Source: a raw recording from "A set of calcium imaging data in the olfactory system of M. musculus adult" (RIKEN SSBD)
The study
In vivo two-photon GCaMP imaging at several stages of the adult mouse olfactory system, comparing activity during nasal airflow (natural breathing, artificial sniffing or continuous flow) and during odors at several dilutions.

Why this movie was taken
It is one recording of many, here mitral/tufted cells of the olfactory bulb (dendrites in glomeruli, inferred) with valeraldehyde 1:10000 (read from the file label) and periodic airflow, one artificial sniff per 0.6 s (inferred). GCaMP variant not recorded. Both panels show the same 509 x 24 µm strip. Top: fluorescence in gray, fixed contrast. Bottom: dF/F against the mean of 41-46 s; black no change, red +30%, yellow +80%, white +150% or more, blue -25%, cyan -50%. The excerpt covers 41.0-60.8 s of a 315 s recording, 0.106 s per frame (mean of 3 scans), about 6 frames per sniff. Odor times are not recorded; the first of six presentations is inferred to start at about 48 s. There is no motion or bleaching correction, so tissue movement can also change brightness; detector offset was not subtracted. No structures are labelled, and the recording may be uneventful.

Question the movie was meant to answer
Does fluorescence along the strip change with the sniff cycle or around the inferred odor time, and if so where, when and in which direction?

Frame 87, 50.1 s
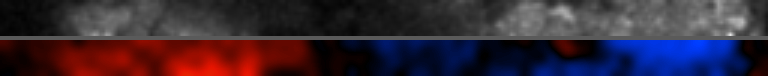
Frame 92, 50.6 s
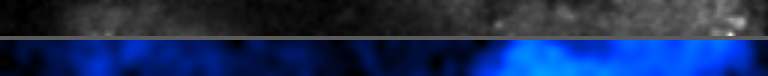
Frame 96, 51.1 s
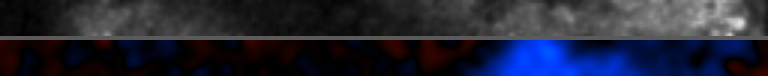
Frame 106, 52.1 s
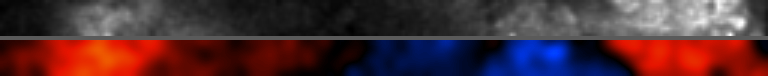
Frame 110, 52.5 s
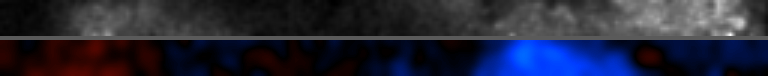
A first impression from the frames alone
Odor burst, missed sniff, ordinary sniff, then several enlarged sniff responses. Seen: the outer lobe bursts on two sniffs, gives no third burst at 50.1-50.6 s, and rises by only about 10-15% near 50.8-51.0 s. It then jumps to about 40-50% at 51.6 and 52.1 s against pre-odor peaks of 6-10%, and declines over about 8 s. Inference: simply fading odor should decline monotonically, so the delayed second growth suggests a refractory or inhibited phase followed by raised gain, release from inhibition, or a second low-concentration odor wave. The enlarged responses return to the late airflow phase rather than the early odor phase, which favors changed gain somewhat. The odor valve timing is unknown.

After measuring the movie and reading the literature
One odor-activated patch keeps enlarged sniff responses afterwards
In one odor presentation to one mouse, a patch of the olfactory bulb burst on two sniffs, dropped back to an ordinary or smaller sniff response for one, then grew over several sniffs to almost three times its usual response and faded over seconds, while the equally active patch beside it did not.

The tests that would settle the cause could not be run: there is no valve or detector trace, no blank, no other movie, and only one of six presentations. What follows is one event in one animal.

A patch on the left of the strip does something its neighbour does not. Before the odor it rises and falls with each artificial sniff by 26±2%. The odor drives two bursts near 245%. From 51.2 s on, 16 of 16 sniffs exceed the largest of 12 pre-odor sniffs, reaching 79% and fading with a time constant near 6 s. Growth then decay describes this better than decay alone. The inner lobe, whose burst was larger, exceeds its pre-odor range on 1 of 16 sniffs, and the bright patch shrinks. A dim region at x 255-315 enlarges weakly (9 of 16), so the effect is not strictly confined to one lobe. No sideways movement was found; axial movement is untested. Frame averaging and sparse sampling do not explain it, because a fitted sine gives the same count.

Two details of the finding change. The third sniff was not shown to be missed: a response about 0.7±0.13 of usual size rides on the burst decay. This depends on nine frames and an assumed decay. And the next sniff, at 50.6 s, is already enlarged (43% against a maximum of 29%); growth continues to about 53 s.

The simplest account is a trace of valeraldehyde left in the tubing or nose, driving the most sensitive patch. The outer lobe did rise first, and across the left patch early rise goes with later enlargement. Against this, part of the bright patch also rose fairly early yet shrank afterwards, so separate suppression must be added. That suppression recovers over about 10 s, too slowly to set the growth.

The reader preferred raised gain, since enlarged sniffs peak late, at 337 ms, nearer to the pre-odor 318 than to the bursts' 260. The return is not exact, and weak odor could also act late, so phase does not decide. A second odor pulse is made less likely, not excluded, by the right-hand region. A nasal metabolite would be expected to modulate weakly with sniffs.

The nearest paper opened, PMC8059884, already shows slow return after odor and growth over sniffs, differing between glomeruli. What remains is the order: burst, near-ordinary sniff, regrowth. A paper on odor afterimages could not be opened, nor the likely source found. I score a new case of a known kind, with modest interest.

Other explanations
1. Changed gain on the airflow response in this patch (release from inhibition, or facilitation). FOR: phase 337 vs 318 ms, not 260; troughs near pre-odor levels; growth over about 4 sniffs. AGAINST: the inner lobe, with a bigger burst (327%), shows none (1 of 16 sniffs); phase is slightly later than before odor; weak odor could also act late. Needs airflow without lingering odor: not run. About 0.25.

2. A second, weak odor wave at about 51.5 s. FOR: would give delayed growth only where sensitivity is highest. AGAINST: the right-hand region, suppressed during the odor (peaks 14 and 8%), shows no second suppression (28% and 41% at 51.2 and 51.8 s); but a weak wave might not suppress it. Needs a detector trace: not available. About 0.15.

3. Nasal metabolite (valeric acid) accumulating. FOR: slow, delayed; aldehyde metabolism known (PMC13684750). AGAINST: this lobe rose earliest; published metabolite drive is poorly sniff-modulated, this is strongly modulated. About 0.1.

4. Axial motion, imaging or other. AGAINST: no lateral shift, neighbours unchanged or opposite. About 0.05.

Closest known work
NEAREST OPENED: PMC8059884 (passages read), glutamate input to mouse M/T dendrites. Same: some responses return slowly after odor offset, others grow over repeated inhalations, and they differ between glomeruli for one odor; M/T calcium follows. Differs: facilitation is described during a maintained odor. Left as new: the order burst, near-ordinary sniff, regrowth near the airflow phase, seen once.

Patterson, Lagier and Carleton 2013 (PMC3761593; not open; title only): odor representations persist as an 'odor afterimage'. May already cover this; unchecked.

PMC6397952 (passages read): M/T responses depend on the previous sniff's concentration. Differs: spikes, concentration steps; no seconds-long regrowth in the passages read.

PMC8474650 (passages read): M/T adaptation. Differs: later responses decrease.

PMC13684750 (passages read): delayed responses from nasal metabolism. Differs: weakly sniff-modulated.

PMC3610170 (passages read): apparent offset responses from sniff bursts. Differs: here the sniff clock is constant.

PMC7378796 (passages read): baseline sniff locking.

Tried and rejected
- Missed third sniff: a sniff-phase bump is recovered in outer, inner, x 255-315 and right regions, much less in the bright patch (0.16±0.06). A half-cycle-shifted template fits the outer lobe only moderately worse (rms 3.8 vs 2.6) with negative gain, which is nearly the same curve; quarter-cycle shifts fit badly (6.9, 6.8).
- Airflow pause: right-hand region cycles fully (64% vs 69.5±5.8%).
- Raw-data processing: 0.106 s frames, each the mean of 3 scans, sample a sniff about 5.7 times, so raw peaks can beat. The fitted fundamental, which resists this, also gives 16 of 16 and a mean ratio of 2.44 over 51-58 s. Averaging lowers true peaks but cannot make one lobe grow while the right-hand region stays at 0.99. Projection: a single optical strip as far as recorded, so out-of-focus light may blur regions, notably dim x 255-315. The excerpt holds one presentation, so trial-to-trial variation cannot be excluded. No bleaching correction, but bleaching would not enlarge responses.
- Lateral motion and repeated frames: none (an earlier attempt failed on a software argument).
- Saturation: slight, bursts only.
- Monotonic decay: poor fit.

